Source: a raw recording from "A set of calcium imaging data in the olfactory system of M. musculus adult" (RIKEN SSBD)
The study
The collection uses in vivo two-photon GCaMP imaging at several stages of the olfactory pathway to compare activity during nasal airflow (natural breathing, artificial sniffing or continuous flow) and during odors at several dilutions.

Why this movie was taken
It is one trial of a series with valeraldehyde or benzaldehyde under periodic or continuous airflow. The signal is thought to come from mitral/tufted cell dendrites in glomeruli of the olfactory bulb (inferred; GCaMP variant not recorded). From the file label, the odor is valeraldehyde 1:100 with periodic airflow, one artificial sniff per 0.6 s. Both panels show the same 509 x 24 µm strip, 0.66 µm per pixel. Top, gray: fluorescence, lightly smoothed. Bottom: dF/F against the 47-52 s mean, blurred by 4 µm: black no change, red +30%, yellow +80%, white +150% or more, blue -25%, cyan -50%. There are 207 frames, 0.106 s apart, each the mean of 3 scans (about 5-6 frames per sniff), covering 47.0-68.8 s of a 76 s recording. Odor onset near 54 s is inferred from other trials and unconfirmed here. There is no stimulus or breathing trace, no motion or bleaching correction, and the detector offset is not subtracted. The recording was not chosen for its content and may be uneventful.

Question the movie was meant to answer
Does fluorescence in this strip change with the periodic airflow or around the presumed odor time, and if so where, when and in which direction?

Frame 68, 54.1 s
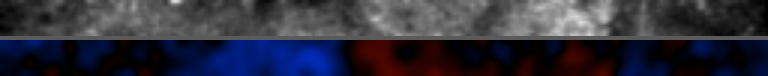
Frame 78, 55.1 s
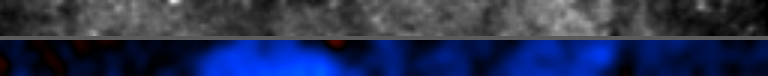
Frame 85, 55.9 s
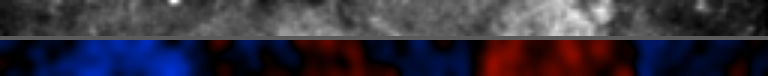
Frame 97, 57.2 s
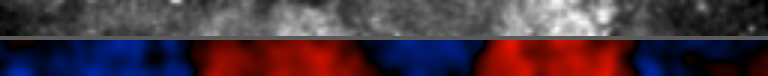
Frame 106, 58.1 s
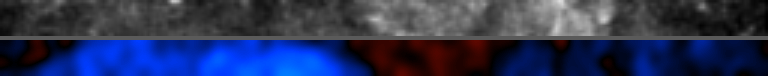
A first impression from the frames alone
Valeraldehyde reverses the sniff-phase order of two glomeruli, and the old order returns afterwards. Before 54.4 s the second glomerulus leads the first by a small fraction of a frame on most rises (at 52.3 and 54.1 s the first is still low while the second is at its mean). From 54.6 s the first rises and falls about 0.1 s earlier and is deeply low while the second is near or above its mean (55.7, 56.3, 58.1 s). By 61.3-61.4 s the first lags again. A shared movement or bleaching cannot give a reversible change in relative phase. The first glomerulus therefore keeps firing but at a new phase, so the odor may be coded there by timing, replacing a later airflow-driven response with an earlier, truncated odor-driven one. That mechanism is inference.

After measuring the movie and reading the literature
Odor reverses firing order of two glomeruli
In two of two trials with valeraldehyde, one olfactory bulb glomerulus that normally brightens just after another on each artificial sniff brightened before it for about six seconds, and then the old order came back.

What is missing comes first: no blank valve trial, no stimulus or sniff trace and no sensory-axon imaging were available. The cause is therefore untested, and the odor's start and end are inferred.

The observation is real. Without odor, the right-hand glomerulus (E, the reader's second) rises slightly before the left-middle one (C, the reader's first). C trails on 52 of 52 such sniffs in two trials, by 14-56 ms, and leads on 20 of 20 sniffs at 54.7-60.2 s, by 45-115 ms. Both trials come from the same field. Averaging of three scans cannot make this: a simulated true lag of 32 ms reads 16-42 ms and never reverses. Mean movement is at most 0.14 px and no frames repeat. The smoothing and color scaling do not matter, because gray values were measured.

The interpretation needs correcting. Against a common sniff clock, both glomeruli move: on average C is 49-63 ms earlier and E 51-52 ms later. The share changes with time. On the first affected sniff only C moves, by roughly 130-160 ms; E's delay then builds while C's advance shrinks. The flank A keeps its average time although it is suppressed, but on that first sniff it fires a large burst about 110 ms late.

C's response is not merely cut short. At the same sniff phase it is brighter with odor at 40-140 ms and dimmer after 200 ms, in both trials. Correcting for slow indicator decay leaves C 48-63 ms earlier and E 36-58 ms later. In the one continuous-airflow valeraldehyde trial, C has no rhythm until the odor arrives and then has a strong one, while E's is shallow and nearly opposite in phase. In two benzaldehyde trials E moves 17-25 ms earlier instead; C is nearly silenced and cannot be timed. Together this favors odor-specific timing over a common valve effect, though a flow effect particular to each glomerulus stays open.

At the inferred end of odor, C returns to trailing on one sniff whose peak is still low, in both trials. It overshoots late there, and in the main trial E needs about three sniffs to recover. So the return is not a clean switch.

Whether odor replaces the airflow drive or adds to it, where the suppression arises, and whether the animal reads the order are all untested. The nearest paper opened, PMC8059884, describes inhalation-linked latencies that depend on odor and glomerulus. The likely source, Iwata, Kiyonari and Imai 2017, has phase coding of odor identity as its title and could not be read. I call this a clear new case of a known kind, from one field and two trials.

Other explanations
1. Valve switching changes flow or timing: one common time shift is contradicted by opposite shifts of C and E in 2 of 2 trials and by A's average; a glomerulus-specific flow effect is open without blank trials. 12%. 2. Pure suppression truncating C: contradicted by C being brighter at 40-140 ms at matched phase and early on the first affected sniff in 2 of 2; truncation clearly contributes. 8% as whole cause. 3. Indicator saturation or slow decay delaying E: fits its gradual build-up; against, the delay survives decay correction and E is earlier in benzaldehyde at similar amplitude. It cannot advance C. 5% as whole cause, likely some contribution to E. 4. Motion, frame averaging, display: mean shifts at most 0.14 px, no repeated frames; averaging of 3 scans gives +16 to +42 ms for a true +32 ms lag and never a reversal. Under 2%. 5. Source of C's low mean (receptors or lateral inhibition): not separable here.

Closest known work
Nearest opened: PMC8059884 (passages), glomerulus- and odor-specific inhalation-linked latencies and suppression in mitral/tufted and glutamate signals. Same: timing depends on odor and glomerulus. Differs: the passages read show no reversal of an airflow-driven order between two glomeruli. Others opened as passages: PMC6597857, diverse mitral/tufted latencies with artificial inhalation at 0.25 Hz; PMC3432043, odor changes the respiration pattern type of some single rat M/T cells, electrophysiology; PMC3027679, airflow alone entrains some M/T cells; PMC13116878, reports that Iwata et al. saw airflow responses in about 50% of OSN glomeruli and 80% of mitral glomeruli; PMC7335155, receptor-level antagonism. Not opened: Iwata et al. 2017, by title the closest of all. Left as new, if that paper does not show it: the paired reversal with its onset and offset sequence in one field.

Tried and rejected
Rejected: one common timing shift; motion and repeated frames; frame-averaging null; truncation as the whole cause; saturation as the whole cause. Uninformative: benzaldehyde phase of C/B (amplitude 0.006-0.015) and phase of D (baseline 0.013-0.024). My first matched-phase test used 50-ms bins of 2-9 frames with uneven phase coverage; it was replaced by a bootstrap over sniffs. A first clock fit failed on syntax and was rerun. My first draft's claims that A never moves, that C and E share the swing evenly, and that mean movement stays under 0.1 px were too strong and are corrected.

